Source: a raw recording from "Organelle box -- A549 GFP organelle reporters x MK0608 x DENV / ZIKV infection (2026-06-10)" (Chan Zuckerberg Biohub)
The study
Live A549 human lung adenocarcinoma cells carry one GFP organelle marker and one mCherry virus reporter. They are filmed with or without dengue or Zika virus, and with MK-0608, a chemical inhibitor of viral genome replication, or its solvent DMSO.

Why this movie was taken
It is one of 16 fields of the dengue plus MK-0608 (30 µM) condition, well D1; comparison wells are dengue with DMSO, and uninfected with either. Top left: GFP-SEC61B (endoplasmic reticulum), maximum projection that may not span the whole cell depth. Top right: label-free phase, one plane. Bottom left: mCherry pAL40, a DENV infection sensor. Bottom right: merge, GFP green, mCherry magenta. From general knowledge, not the record, such sensors are anchored in the endoplasmic reticulum and enter the nucleus once cut by viral protease. Four frames at 0, 6, 12 and 18 h after the first; filming began a few hours after virus was added, dose not given. 0.352 µm per pixel, spinning-disk confocal, gamma 0.7, fixed contrast; bright parts can saturate. Bleaching, drift and focus are uncorrected; cells can move, divide or detach unseen between frames. Fields of one well may overlap and are not independent replicates.

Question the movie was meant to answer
In dengue-exposed cells given MK-0608, what happens over 18 h to the sensor's distribution, the SEC61B signal and the cells?

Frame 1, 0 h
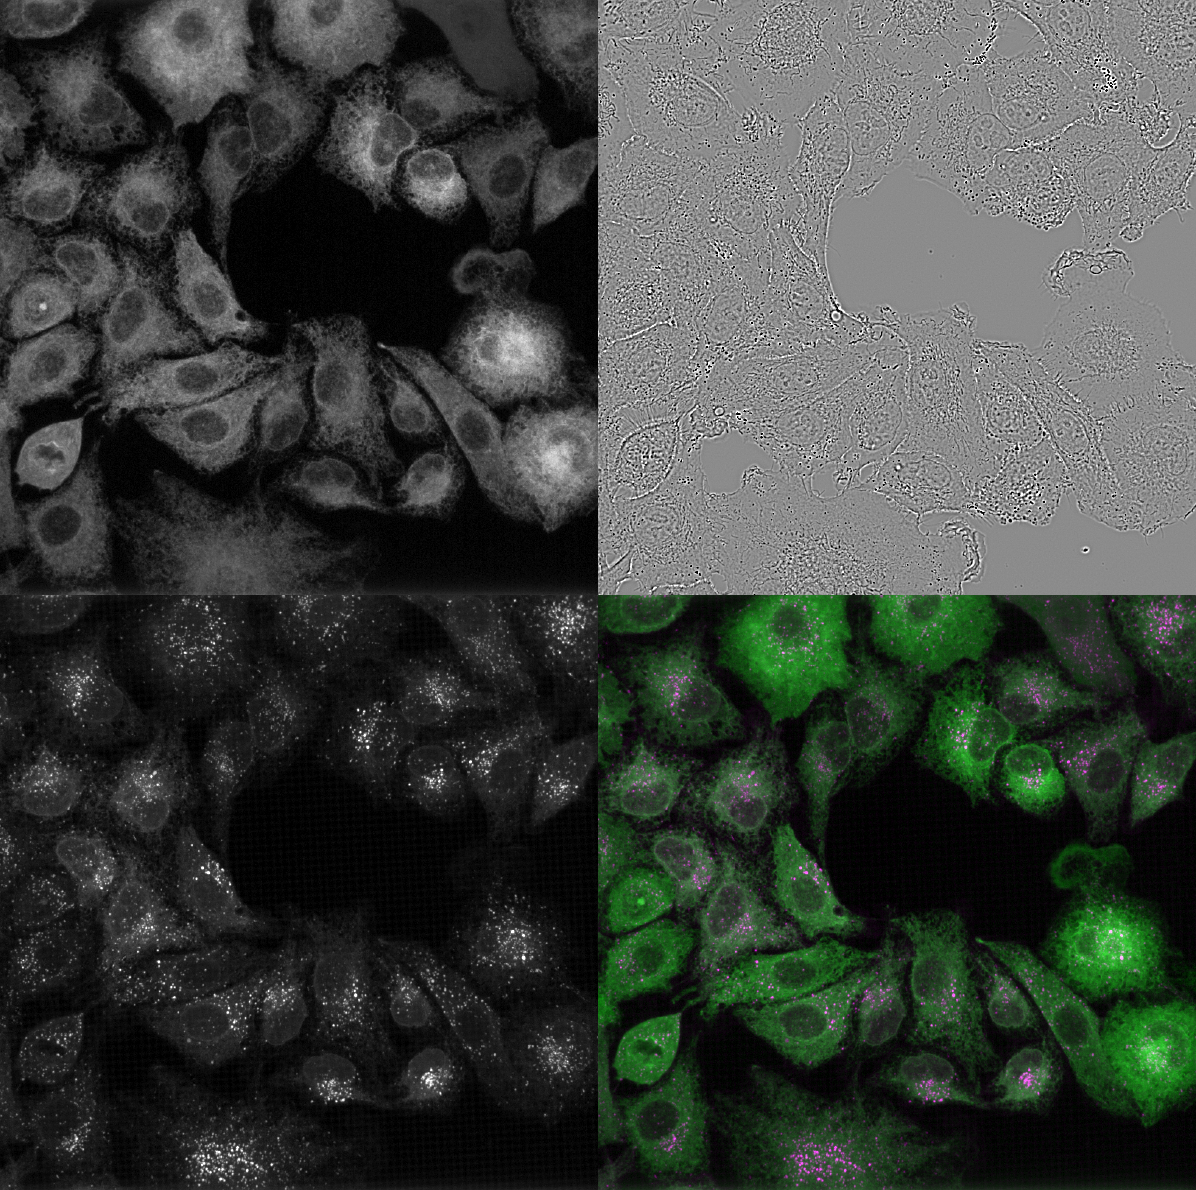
These A549 cells house the machinery dengue needs: their endoplasmic reticulum (ER) is where the viral RNA is translated into a polyprotein, cut by the NS2B-NS3 protease and copied on remodelled membrane. SEC61B, a translocon subunit, marks that ER as a lacy network continuous with the nuclear envelope. The sensor should stay tethered to ER until viral protease releases its mCherry into the nucleus. MK-0608, a nucleoside analogue, is known to block the flavivirus polymerase; incoming genomes could still be translated, but little new template should follow. The film therefore asks whether protease activity ever becomes detectable.

At this early time the sensor looks largely uncut: it outlines ER and nuclear rims, and most nuclei are only about as bright as the cytoplasm around them. A few, mainly along the lower edge of the gap, look faintly filled, but uninfected cells include such nuclei too. The brightest signal is in juxtanuclear puncta lacking matching SEC61B spots, probably lysosomes, where mCherry keeps its fluorescence (PMC3931630). Uninfected cells carry them as well, so they do not report virus. Early infection before protease accumulates would look the same, so this frame cannot yet credit the drug.

The cells are spread and attached around an open gap, with intact ER. SEC61B brightness varies widely between neighbours, most likely from unequal reporter expression. One compact cell at the left excludes SEC61B from a central bar, probably a metaphase plate, suggesting the population is still cycling.

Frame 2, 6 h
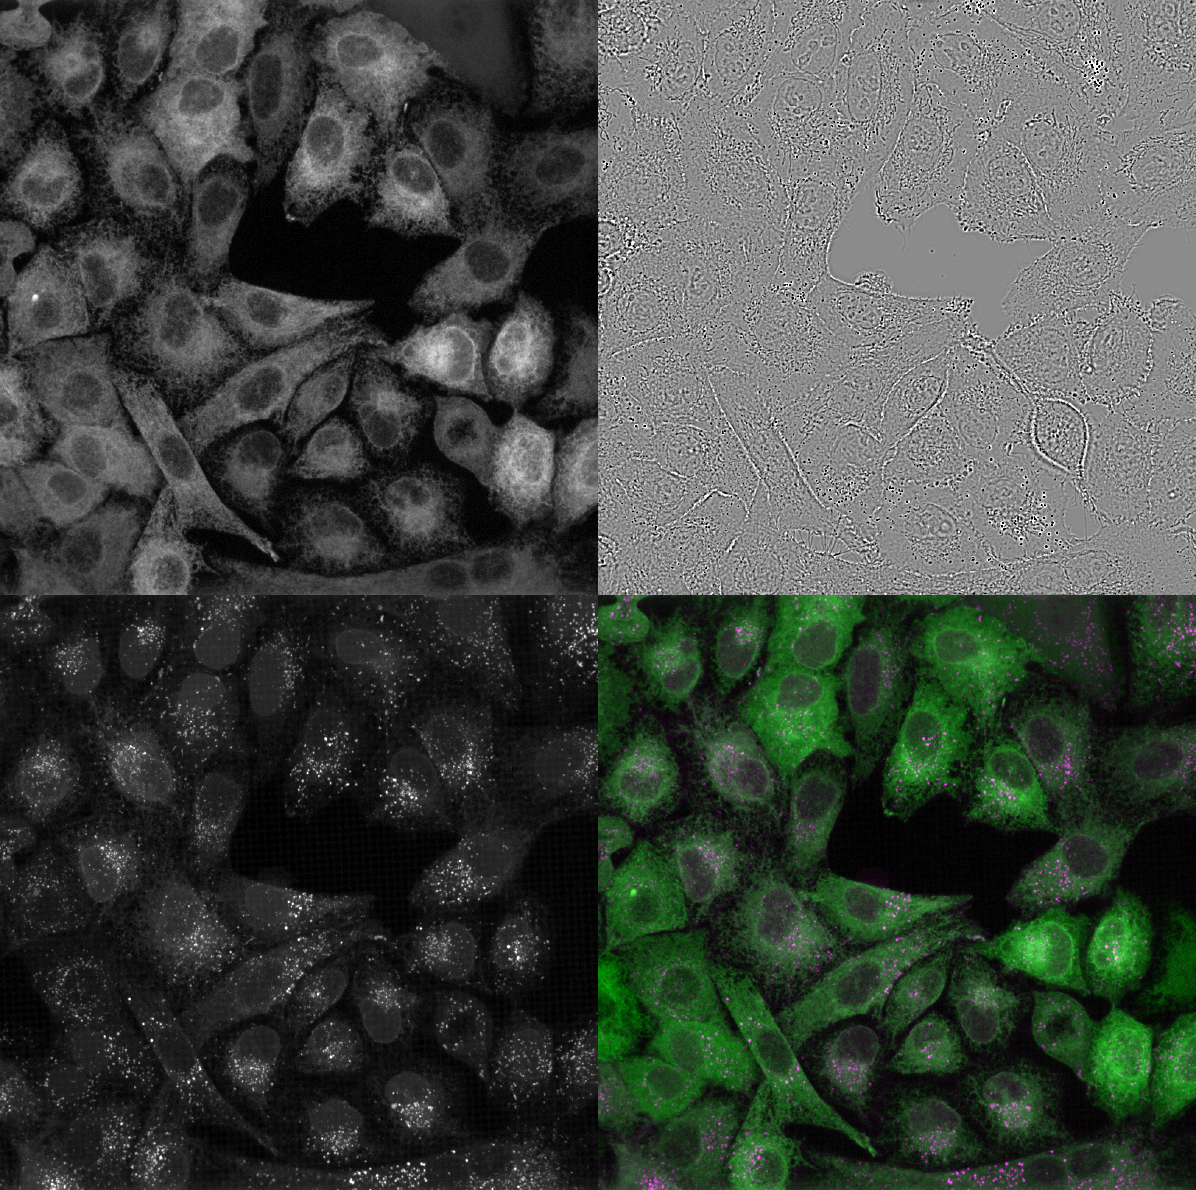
Some cells now seem to hold released sensor in their nuclei. At 0 h most nuclei were no brighter than their cytoplasm. By 6 h about a third of those sampled, clearest along the upper edge and in the lower centre, are evenly filled to more than twice the surrounding signal. SEC61B still outlines these nuclei as dark, so ER signal overlying them is an unlikely cause. Uninfected cells at 6 h, with or without the drug, show such filling in only about a tenth, so infection probably drives the excess. Dengue-infected cells given DMSO already show it in roughly three quarters of a sampled field, so cleavage under MK-0608 is under way but lagging. Incoming genomes may be translated into some protease before MK-0608 limits further RNA synthesis, or the inhibition may be incomplete.

The puncta persist, as in uninfected cells, consistent with slow lysosomal turnover of mCherry.

SEC61B shows no obvious ER collapse. Cells have moved in and roughly halved the open area, and close bright pairs may be daughters of earlier bright cells, though no division was seen. A thickened, spindle-shaped cell at lower right excludes SEC61B and sensor from an irregular centre without a nuclear rim, so it is probably in mitosis. Widespread death is not evident.

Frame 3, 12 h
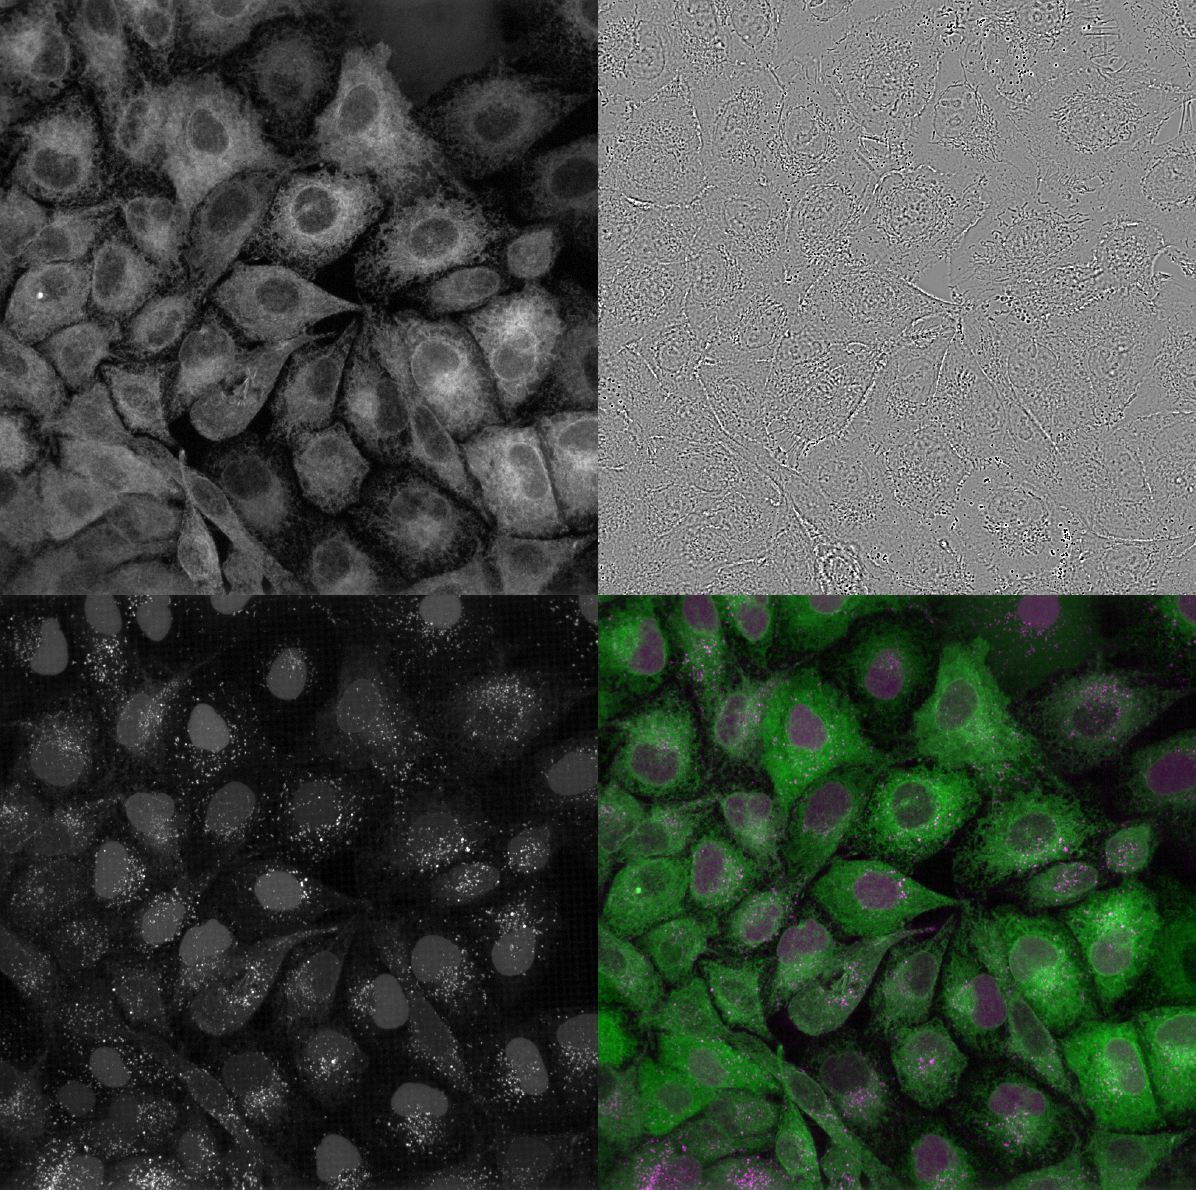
Released sensor is building up in nuclei, so protease cleavage has become detectable in many cells despite MK-0608. The faint nuclear fill suspected at 6 h is now plain: more than half of the nuclei hold even mCherry well above their cytoplasm, while neighbours still show dim or barely filled ones. A cell with little SEC61B at the upper right also has a filled nucleus, so GFP bleed-through does not explain it. The patchiness fits unequal infection, though sensor expression may differ too. Uninfected cells at this time still keep their sensor out of the nucleus, so the rise depends on infection. Infected cells in DMSO are further ahead: nearly all their nuclei are filled, mostly more brightly, and the filling seen here resembles theirs about 6 h earlier. Protease made from incoming genomes could still be cutting sensor, or replication may be slowed rather than stopped.

SEC61B still forms a network. A few filled nuclei sit beside or are indented by a dense ER patch, but such patches are no more extensive than at 0 or 6 h, whereas infected DMSO cells now carry compact, very bright ER masses beside most nuclei. The drug therefore seems to hold back this remodelling. One lower-central cell has no clear nucleus but needle-like SEC61B strands around dark patches, probably a mitotic cell. Cells have nearly closed the gap, without widespread death.

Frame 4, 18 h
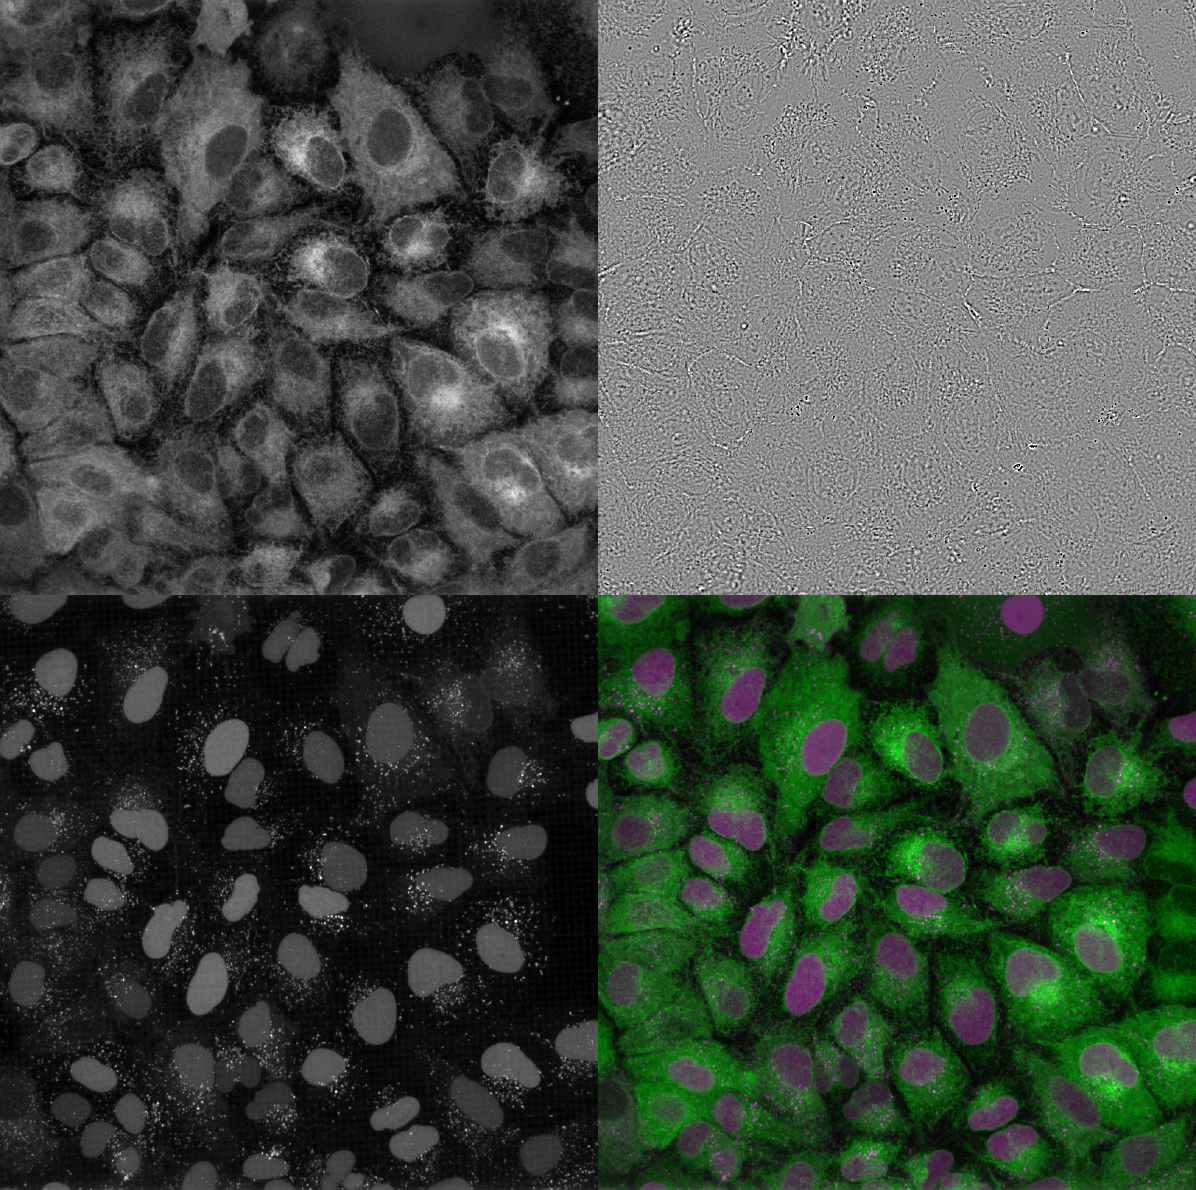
Viral protease has now cut sensor in most of these cells, so MK-0608 has not kept its activity undetectable. Nearly nine in ten nuclei hold even mCherry clearly above their cytoplasm, many brighter than at 12 h, while the cytoplasmic haze has thinned, as expected if ER-tethered sensor is being converted to the nuclear form. The puncta have dimmed too, with fewer bright ones, perhaps because less intact sensor reaches lysosomes. Uninfected cells keep their haze and most of their puncta brightness over the same 18 h, so bleaching alone is unlikely to explain either loss. Some nuclei at the left and lower left stay dim, and a pair at the upper right still has reticular sensor around dim nuclei, so those two express sensor that is mostly uncut. Filling remains below that of infected DMSO cells at 12 h, so cleavage is delayed by at least about 6 h.

The ER has changed far less. SEC61B is moderately denser beside some filled nuclei, but uninfected cells also show juxtanuclear density and indented nuclei. The compact ER masses of infected DMSO cells, comparable to the perinuclear replication compartments described for Zika (PMC10754076), are largely missing here, even beside equally bright nuclei.

Sensor cleavage therefore proceeds while large-scale ER remodelling is restrained, which fits reduced viral protein output from incomplete inhibition or from incoming genomes alone. The cells have closed the gap into a near-continuous sheet, without widespread death; one retracted cell at the upper edge has sensor throughout and may be rounding up or dying.

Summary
Dengue uses the ER to make its polyprotein, and its protease should free ER-anchored sensor to enter nuclei. At 0 h the sensor looked largely uncut: most nuclei were no brighter than their cytoplasm, with faint reticular signal and bright, probably lysosomal, puncta. By 6 h about a third of nuclei were weakly filled. By 12 h more than half held clear mCherry, and by 18 h nearly nine in ten did, often more brightly, while cytoplasmic haze and puncta brightness declined. Uninfected cells showed no such shift, so the signal depends on infection. Infected cells in DMSO reached each stage at least about 6 h sooner. Protease thus builds up late and unevenly under MK-0608, which blocks RNA synthesis rather than the protease itself. Protease made from incoming genomes, incomplete inhibition or both could produce it; reported half-maximal doses against flaviviruses including dengue are 5 to 15 µM (PMC4862633), not far below the 30 µM used. SEC61B remained a spread network, with at most modest juxtanuclear density at 18 h, whereas infected DMSO cells packed their ER into compact bright masses by 12 h. Meanwhile the cells closed the gap into a near-continuous sheet, without obvious widespread death.

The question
The movie answers the descriptive question largely, and the comparison wells show the likely effect of the drug. The sensor moved from little nuclear signal (0 h) through weak filling (6 h) to clear (12 h) and then predominant nuclear signal (18 h). SEC61B showed no ER collapse and no field-wide concentration beyond the range of uninfected cells. Cells stayed attached and became denser, through division, migration or both. Against infected DMSO cells, MK-0608 delayed cleavage and largely prevented the dense juxtanuclear ER; against uninfected cells, cleavage was plainly virus-dependent. These are a few fields from one well per condition, so the size of the effect is uncertain. A second field of this same well was slower still, with many nuclei unfilled at 18 h. Sensor release reports protease activity, not RNA replication, and cells lost between frames cannot be assessed.

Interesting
1. Sensor cleavage and ER remodelling come apart under MK-0608. At 18 h brightly filled nuclei here have only moderate SEC61B beside them, while equally bright nuclei in infected DMSO cells at 12 h have compact, much brighter ER masses. Cleavage may need little protease because it is catalytic, whereas gathering the ER may need abundant viral membrane proteins; the remodelling could also simply follow later. Confidence is moderate to high in the pattern, low in the cause. Test by staining dsRNA, NS3 and NS4B, and by filming longer.

2. Dim nuclei persist at the left and lower left at 18 h, and a pair at the upper right still has reticular sensor around dim nuclei. The pair expresses sensor and probably escaped infection or was infected late; the left groups might instead express little sensor. Confidence is moderate in the grouping, low in the cause. Test with lineage tracking at shorter intervals, then NS3 and total-sensor staining.

3. A cell at the left carries a compact bright SEC61B spot at 0, 6 and 12 h, with weaker local mCherry at the same place; none is evident there at 18 h. If it is the same cell, the spot could be an ER whorl or reporter aggregate. Similar persistent spots occur in uninfected cells, so it need not be viral. Confidence is moderate in persistence, low in identity. Test with photobleaching and correlative electron microscopy.

